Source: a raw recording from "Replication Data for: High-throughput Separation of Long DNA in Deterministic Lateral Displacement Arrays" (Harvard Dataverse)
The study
The authors push purified, dye-stained DNA by pressure through PDMS micropillar arrays (deterministic lateral displacement) and test how DNA length, concentration and flow speed affect its sideways position at the outlet. There are no cells or enzymes; the motion is passive transport.

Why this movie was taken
It is one recording in a series of 5 kbp fragments at two concentrations and several pressures, made to measure lateral distributions across the channel. Here: 32.7 µg/mL, 500 mbar, mean speed in the gaps about 3400 µm/s, outlet region, 5x TE with 3% betamercaptoethanol plus Pluronic, 22 °C. Sample is fed in along one side, next to DNA-free buffer. Flow runs bottom to top (inferred). Grey is widefield fluorescence of DNA stained with a YOYO dye; pillars are unstained (pitch about 18 µm, gaps 2.8 µm, row shift 1/50). 10x, 1.6 µm per pixel; 220 consecutive frames 32.5 ms apart (exposure 31 ms), 26.41 to 33.52 s of a 60 s recording; flow start time unknown. Flow covers over half a pillar pitch per frame, so moving DNA is blurred and apparent motion can be aliased. Slight smoothing, fixed contrast, gamma 0.7; brightness is not comparable between movies.

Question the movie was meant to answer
Where across the channel width is the 5 kbp DNA at the outlet at this pressure and concentration, and is that distribution steady over time?

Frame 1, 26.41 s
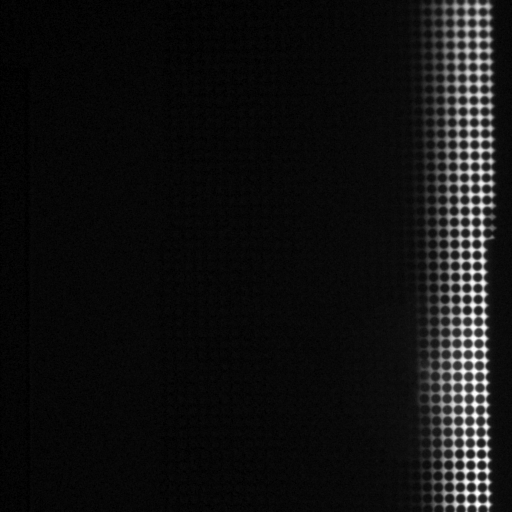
This is a purely physical system: purified 5 kbp DNA coils, carried by pressure-driven flow through a tilted pillar lattice. Each molecule has a contour length of about 1.7 µm and at rest probably forms a coil roughly 0.3-0.4 µm across (twice its radius of gyration). That is below, but not far from, the roughly 0.6 µm critical size that a standard empirical formula gives for these gaps and this row shift. Particles above that size are bumped along the pillar tilt, while smaller ones zigzag with the mean flow, so relaxed coils should mostly zigzag. Fast shear can stretch coils and crowding can make them interact, so effective size depends on speed and concentration, which this series tests.

At this moment the DNA forms a band beside one side wall, about six or seven pillar columns (roughly 110-125 µm) wide. YOYO fluorescence is strongest near the wall and fades over several columns toward the other side, where hardly any DNA is detectable. If flow does run upward, the columns lean away from this wall downstream, so wall-hugging DNA would be largely undisplaced, provided it was fed on this side; reversed flow would reverse that reading. The smooth inner edge probably reflects diffusion and dispersion or mixed trajectories. No dense clumps or waves stand out, but one exposure blurs moving molecules and cannot show steadiness.

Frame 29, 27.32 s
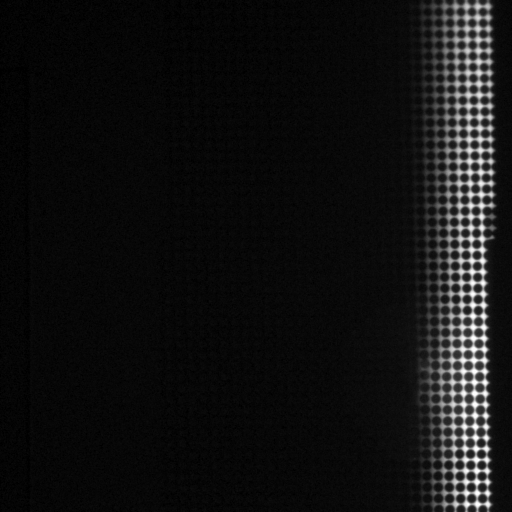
The DNA stream is in an apparent steady state. Over 0.9 s the band keeps its width, its maximum near the wall and its graded inner edge. Sub-percent fluctuations in the YOYO signal travel along the band toward the stretch with the added pillar column, which supports the inferred flow direction. They advance on average two to three pillars per frame, about 1.2-1.5 mm/s, as expected from the stated gap speed and the slower flow in the wider pores. DNA should therefore cross this field in roughly 0.65 s, so the stable profile reflects steady delivery and sideways transport rather than parked molecules.

The wall steps outward by one column where the tilted lattice gains a pillar. The first two pores of the new column carry only about 30% of the signal in the next column, and farther downstream it rises to about 80%. Molecules therefore move back toward the wall instead of all being bumped away, probably slowly because only a thin layer of fluid changes columns at each row; the sheltered corner may add to the dimness. The faint haze at the band's inner edge stays in place, so it is probably adsorbed DNA or a local pillar defect, not a travelling clump. Fluctuations faster than one exposure remain hidden.

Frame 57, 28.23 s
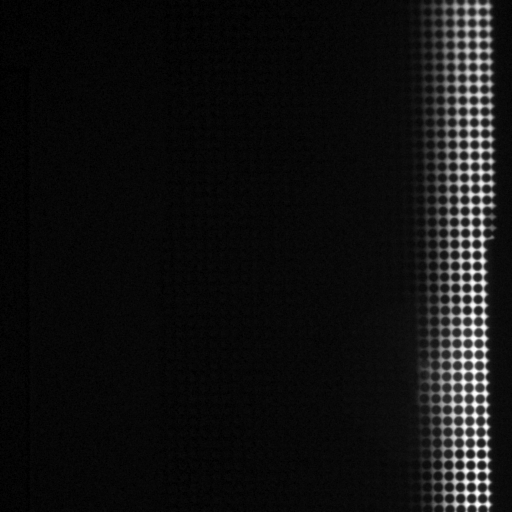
The DNA stream is still in steady transport: over another 0.9 s, a little more than one estimated transit of this stretch, the band keeps its width, peak near the wall and graded inner edge, with no dense wave, clump or sideways drift. Only faint density fluctuations of about 1% or less pass through, carried downstream. Fresh molecules are therefore replacing those that leave at a matching rate, although individual DNA cannot be followed at this speed.

Diffusion alone is unlikely to have built the inner gradient within view. A 5 kbp coil typically diffuses at around 2 µm²/s, so it would wander only about 2 µm per transit, far less than one 18 µm column, whereas the fade spans several columns. Most of the broadening therefore probably accumulated upstream, or in the feed, with pillar-induced dispersion or mixed trajectories possibly contributing.

The inner-edge haze also remains beside the same pillars, strengthening the reading of adsorbed DNA or a local defect. Slower fluctuations over many seconds remain untested.

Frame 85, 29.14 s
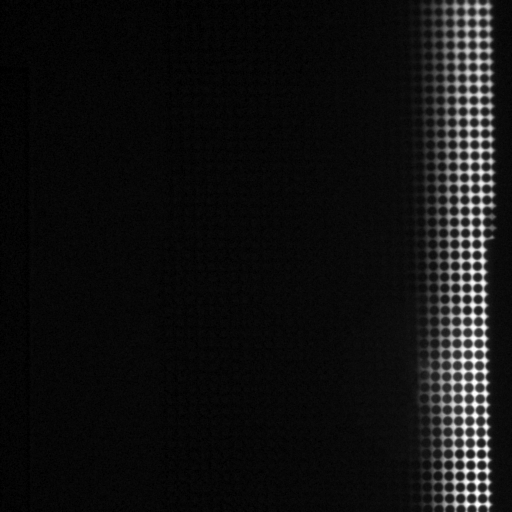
The DNA stream did not visibly change. Its wall-side peak, graded inner edge and dim first gaps beside the added pillar column all persist. The only variation is a set of brightness fluctuations of about 1% or less, which drift downstream with the flow and leave no lasting trace. Steady delivery now spans about 2.7 s, around four estimated transits of this stretch.

The calm is plausible for a dilute solution. Longer lambda DNA begins to overlap at roughly 100 µg/mL (PMC10893274), and shorter 5 kbp coils should need more, probably a few hundred µg/mL, so at 32.7 µg/mL neighbours should entangle little. In other pillar-array work, concentrated long DNA can form waves as stretched, interacting molecules feed elastic stress back into the flow. Here, shear in the gaps (on the order of 2,000 per second) may still stretch individual coils, which relax in about a millisecond. Any such stretching produces no strong collective disturbance, although molecular shape and fluctuations shorter than an exposure remain unresolved.

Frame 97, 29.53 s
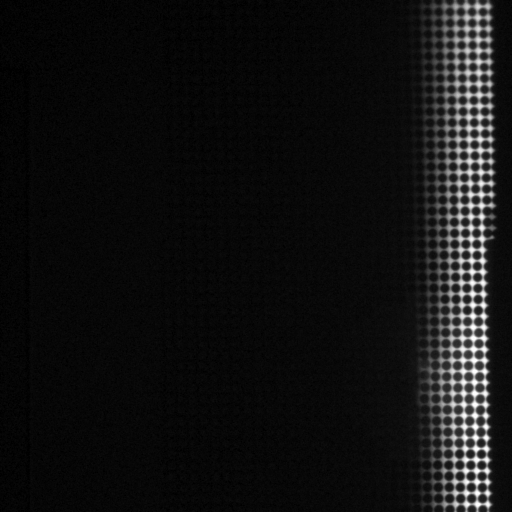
The DNA stream did not visibly change over this 0.4 s, a little over half an estimated transit. Closely spaced sampling strengthens the steadiness reading: fluid should advance only about four or five pillars in 65 ms, so a strong concentration wave many pillars long should have been caught part-way along the band. Only fluctuations of about 1% or less pass, and the wall-side peak and graded inner edge hold. Disturbances shorter than about two pillars would still blur out within an exposure.

The inner-edge haze is again fixed, and it sits at the edge of a larger patch. Across about 14 rows the pillars look roughly twice as bright, relative to the pores, as those before and after, and a faint glow with edges along pillar rows reaches several columns past the band. Pillars carry no dye, so DNA solution has probably seeped into a thin gap above or below them where bonding is imperfect. Adsorbed DNA or out-of-focus glow could contribute, but glow alone should not end so abruptly. The band's width remains similar on either side of this patch, so it has no obvious lasting effect on where the passing DNA travels.

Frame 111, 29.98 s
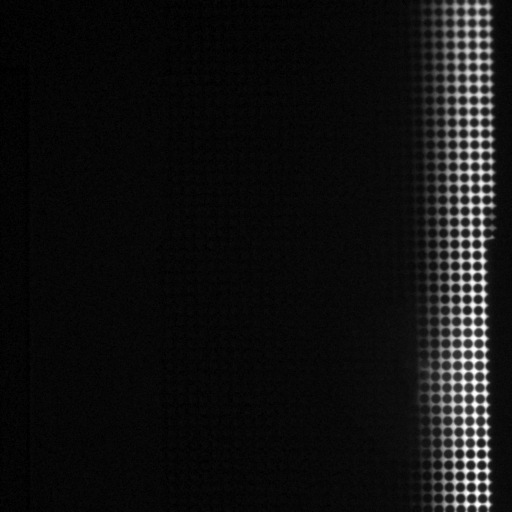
The DNA stream did not visibly change over this 0.45 s, about two-thirds of an estimated transit. Its wall-side peak, graded inner edge and fixed haze all hold, extending apparent steadiness to about 3.6 s.

The steady band also shows how the molecules travel on average. Over the roughly 46 rows in view, the lattice shifts sideways by nearly one column (about 17 µm), yet away from the hazy patch the band's half-maximum edge stays within about 2 µm of the same place across the channel. If most edge molecules were bumped continuously, that edge should follow the lean of the columns. Its failure to do so indicates that most coils slip between columns and follow the mean flow, as in zigzag or mixed transport. This comparison does not depend on flow direction. It describes the net path over one field, so a minority of bumped molecules, or a slow net displacement along the whole device, could still go unnoticed.

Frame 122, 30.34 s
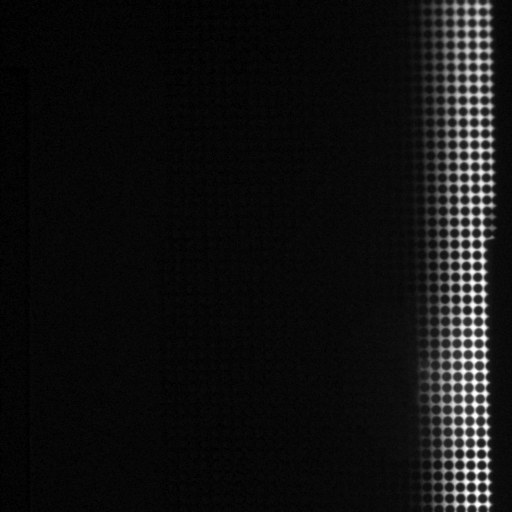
The DNA stream did not visibly change over this 0.36 s, somewhat over half an estimated transit. Its wall-side peak, graded inner edge and dim first gaps beside the added column all hold, extending apparent steadiness to about 3.9 s. Because the relative flows of sample and buffer set how wide the DNA stream enters, the constant width also suggests that their balance is stable.

The inner-edge haze and its greyer pillars neither spread nor fade. DNA stuck there would receive far more light than passing molecules, so its YOYO should bleach first. The absence of obvious dimming could mean that bleaching is slow, since betamercaptoethanol limits photodamage, or that fresh DNA exchanges with the stuck pool. It also fits a thin gap over the pillars that flowing solution keeps filled, or light from the passing stream being scattered by a local defect, with little DNA actually held. This movie does not separate those options.

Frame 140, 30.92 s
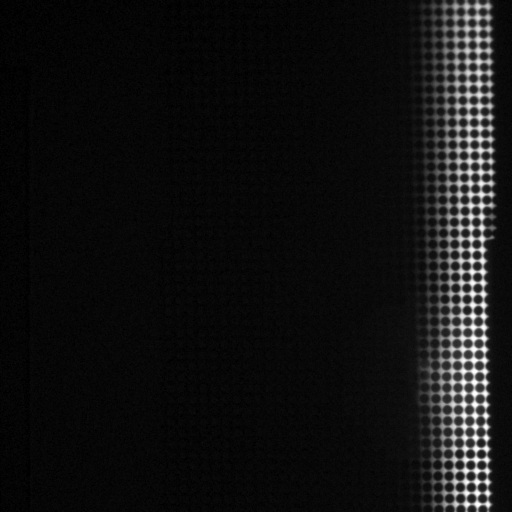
The DNA stream did not visibly change over this 0.58 s, nearly one estimated transit. Its wall-side peak, graded inner edge and fixed haze hold within flicker of about 1%, extending apparent steadiness to about 4.5 s.

A steady stream should carry the same amount of DNA past every row, yet its wall-side YOYO signal looks weaker toward the downstream end. Sideways spreading does not readily explain this, because the band is about equally wide at both ends, and the lattice has moved the wall inward and then stepped it back out by nearly one column in between. Uneven illumination is the best explanation: the dye-free background beside the array also darkens toward that end. Recordings from the same series at 10 and 20 mbar, where DNA spends far longer in the light, dim by a similar fraction, so bleaching or loss of DNA along the way is unlikely to matter here. The lengthwise dimming therefore says little about the DNA, whereas the sideways profile remains the useful measure of where molecules travel.

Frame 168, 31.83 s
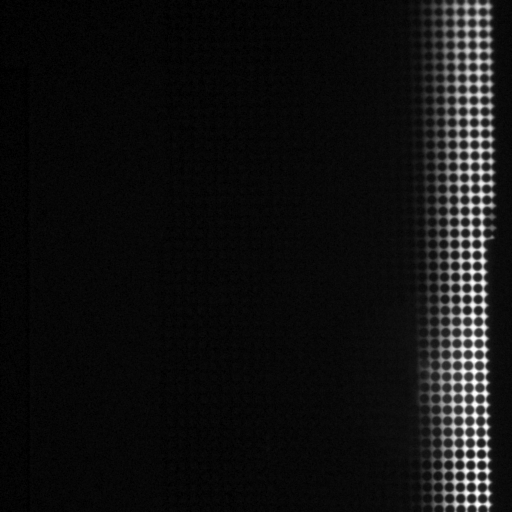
The DNA stream did not visibly change over this 0.9 s, a little more than one estimated transit. Its wall-side peak and graded inner edge hold, extending apparent steadiness to about 5.4 s. The inner-edge haze stays beside the same pillars and keeps its strength to within about 1%, with no sign of DNA building up or washing out.

The empty lattice beyond the band is also informative. Molecules of one length could still split into two populations if some stayed coiled and zigzagged while others behaved as large particles and were bumped. Bumped molecules would move over one column every 50 rows, so a long array should carry them into a separate peak or a long tail away from the main band. About 400 µm of lattice lies beyond the band, ending at a faint edge that appears to be the opposite wall, and its weak glow simply fades smoothly. This favours a single population with similar average transport, although a very sparse displaced fraction could still be too dim to see.

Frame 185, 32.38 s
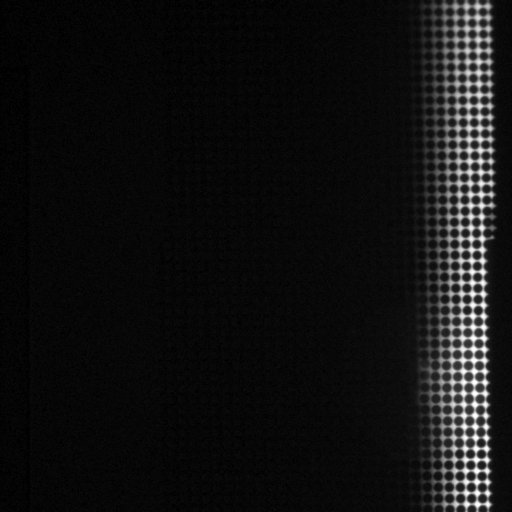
The DNA stream did not visibly change over this 0.55 s, somewhat under one estimated transit. Its wall-side peak, graded inner edge and dim first gaps beside the added column all hold, and the haze stays at the same pillars, so apparent steadiness now extends to about 6 s.

The timescales may explain why one row's disturbance does not build on the next. A molecule should take about 12-15 ms to travel from one pillar to the next, while a 5 kbp coil probably relaxes in about a millisecond. Any stretching in a narrow gap should therefore mostly fade in the wider pore before the following gap. With little memory carried downstream, elastic stress has little chance to accumulate into waves, whereas longer DNA, which relaxes far more slowly, could retain it. The calm band fits this picture, but this movie does not show coil shape or test other lengths.

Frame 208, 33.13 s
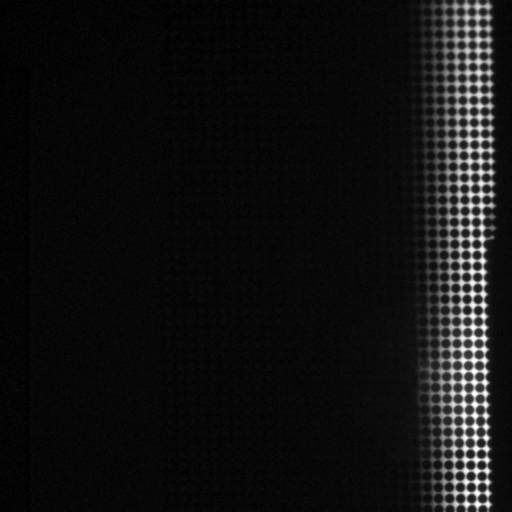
The DNA stream did not visibly change over this 0.75 s, a little more than one estimated transit. Its wall-side peak, graded inner edge and fixed haze all hold. For the movie's question, the 5 kbp DNA stays within about six or seven columns of one wall, out of roughly 29 in the lattice, with a steady profile over about 6.7 s. Slower drift over the rest of the recording remains untested.

Diffusion may still matter on a smaller scale than the columns. During the roughly 12-15 ms between pillars, a coil should wander nearly 0.25 µm. That is close to the roughly 0.3 µm of flow beside each pillar that decides whether a molecule is bumped or slips through. Coils near the critical size could therefore hop in and out of this layer, giving mixed transport rather than a sharp choice. Such mixing would fit the smooth edge and the lack of a separate displaced stream, but so would simple zigzagging of a stream that entered already broad.

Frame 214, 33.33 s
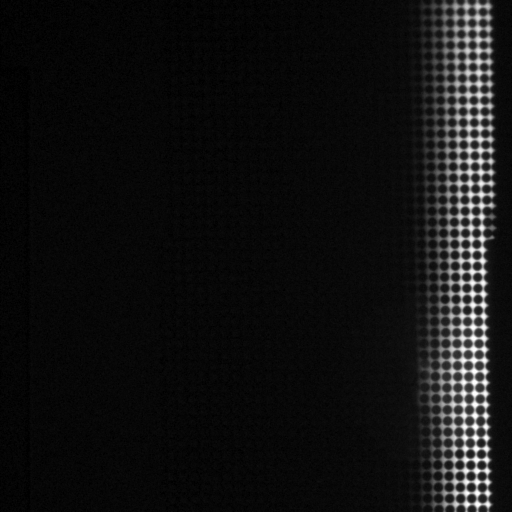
The DNA stream did not visibly change over this 0.2 s, about a third of an estimated transit. Its wall-side peak, graded inner edge and dim first gaps beside the added column all hold, and the fixed haze varies only within flicker, so apparent steadiness now covers about 6.9 s.

The fluid itself gives little reason for unsteadiness. At this speed and gap size the Reynolds number is only about 0.01, so viscosity overwhelms inertia and the solution should follow smooth, repeatable paths around the pillars. Lasting fluctuations would then have to come from an uneven feed or pressure, from clogging, or from elastic stress in the DNA, and none has a visible effect here. The faint density variations of about 1% that the flow carries past could simply be slight unevenness in the feed. For 5 kbp DNA under these conditions, the outlet profile therefore looks steady and wall-hugging in this stretch. Whether that position reflects zigzag or mixed transport cannot be settled without comparing it with the inlet.

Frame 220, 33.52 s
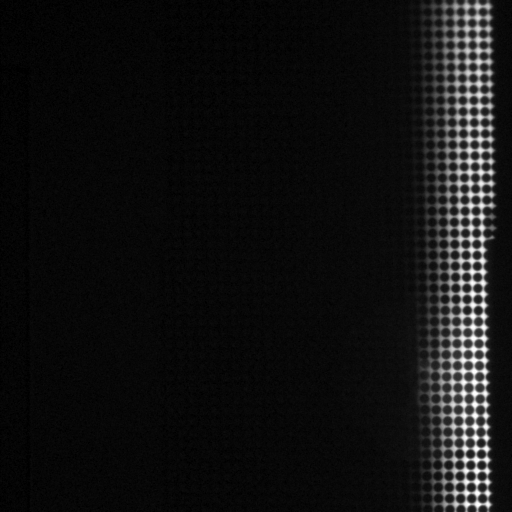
The DNA stream did not visibly change over this last 0.2 s, about a third of an estimated transit. Its wall-side peak, graded inner edge and fixed haze all hold within flicker, so this excerpt ends with about 7.1 s of apparent steadiness, roughly ten or eleven transits.

Free diffusion alone probably cannot account for the graded edge, even over the upstream part of the device. At around 2 µm²/s, a 5 kbp coil would need about five minutes to spread over two columns. At an average speed of a little over 1 mm/s, that would take tens of centimetres of lattice. The pillars themselves probably spread the stream as molecules change paths around them, or it entered already graded from slower feed channels. Diffusion may matter more at slower flow: in the 10 and 20 mbar recordings of this series the same edge is about twice as gradual. An inlet recording would separate these. For this stretch, the 5 kbp DNA remains a steady, wall-hugging band about six or seven columns wide.

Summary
Pressure-driven flow carries purified 5 kbp DNA coils through a tilted pillar lattice; no cells or enzymes act. Coils larger than a critical size, roughly 0.6 µm here by a standard estimate, should be bumped along the tilt, while smaller ones zigzag with the mean flow. A relaxed 5 kbp coil, probably 0.3-0.4 µm across, lies below that limit, but shear, diffusion or crowding could change how it behaves.

At 26.41 s the stained DNA already formed a band six or seven columns wide (110-125 µm), strongest near one wall and fading inward. The same profile held at 29.14, 30.34, 32.38 and 33.52 s, about 7.1 s or roughly ten or eleven estimated transits. The inner edge moved by less than 1 µm in that time. Density fluctuations of about 1% or less travelled along the band at roughly 1.2-1.5 mm/s, which supports the inferred flow direction and shows that the DNA is continually replaced. No strong wave, clump or separate displaced stream appeared. Dilution and fast coil relaxation could explain this calm, but individual molecules and coil shape were not resolved.

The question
The movie answers most of it. In this stretch, the DNA occupies six or seven columns against one wall, peaks beside it and grades to nearly nothing inward. A faint edge about 29 columns (520 µm) away appears to be the opposite wall, so the band fills roughly the nearest quarter of the channel. The frames at 26.41, 29.14, 30.34, 32.38 and 33.52 s show this profile unchanged, and total signal drifted by less than 1%. Steadiness is therefore clear over 7.1 s, at scales longer than one exposure.

Slower drift over the 60 s recording remains untested. Recordings of the same stretch and concentration at 10 and 20 mbar put the DNA farther from this wall: its mean distance is about 90-105 µm there against 40-50 µm here, and its edge is more gradual. With flow in the supported direction the columns lean away from this wall, so if the DNA was fed on this side it is less displaced at 500 mbar, though longer diffusion or a different feed balance at low pressure could contribute. Without an inlet view, position alone cannot establish absolute displacement.

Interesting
First, the band's inner edge does not follow the column lean: it stays within about 2 µm across 46 rows while the lattice shifts by about 17 µm. Most coils therefore probably zigzag or travel in mixed modes. Confidence is moderate, because only one field is seen. Inlet-to-outlet profiles, with small and large beads as references, would test it.

Second, a haze persists at the inner edge of a patch about 14 rows long, where pillars look about twice as bright. The patch has sharp edges along pillar rows and lies at the same pillars in the other recordings examined, from 10 to 2000 mbar. A lasting device defect is therefore clear, most simply a thin gap above or below the pillars; adsorbed DNA or scattered light could add to it. A buffer flush, bleaching recovery and confocal sections could separate these.

Third, the first two pores beside the added wall column carry only about 30% of the neighbouring signal, then fill along the flow. The same pores are much less dim at 10 and 20 mbar, and also at 2000 mbar with tenfold more DNA, so a shallow corner alone does not explain them. Slow sideways re-entry of DNA could, since only a thin layer of fluid changes columns at each row, but the mechanism is a guess. Tracer beads, sparse DNA with short exposures, and reversed flow could test it.

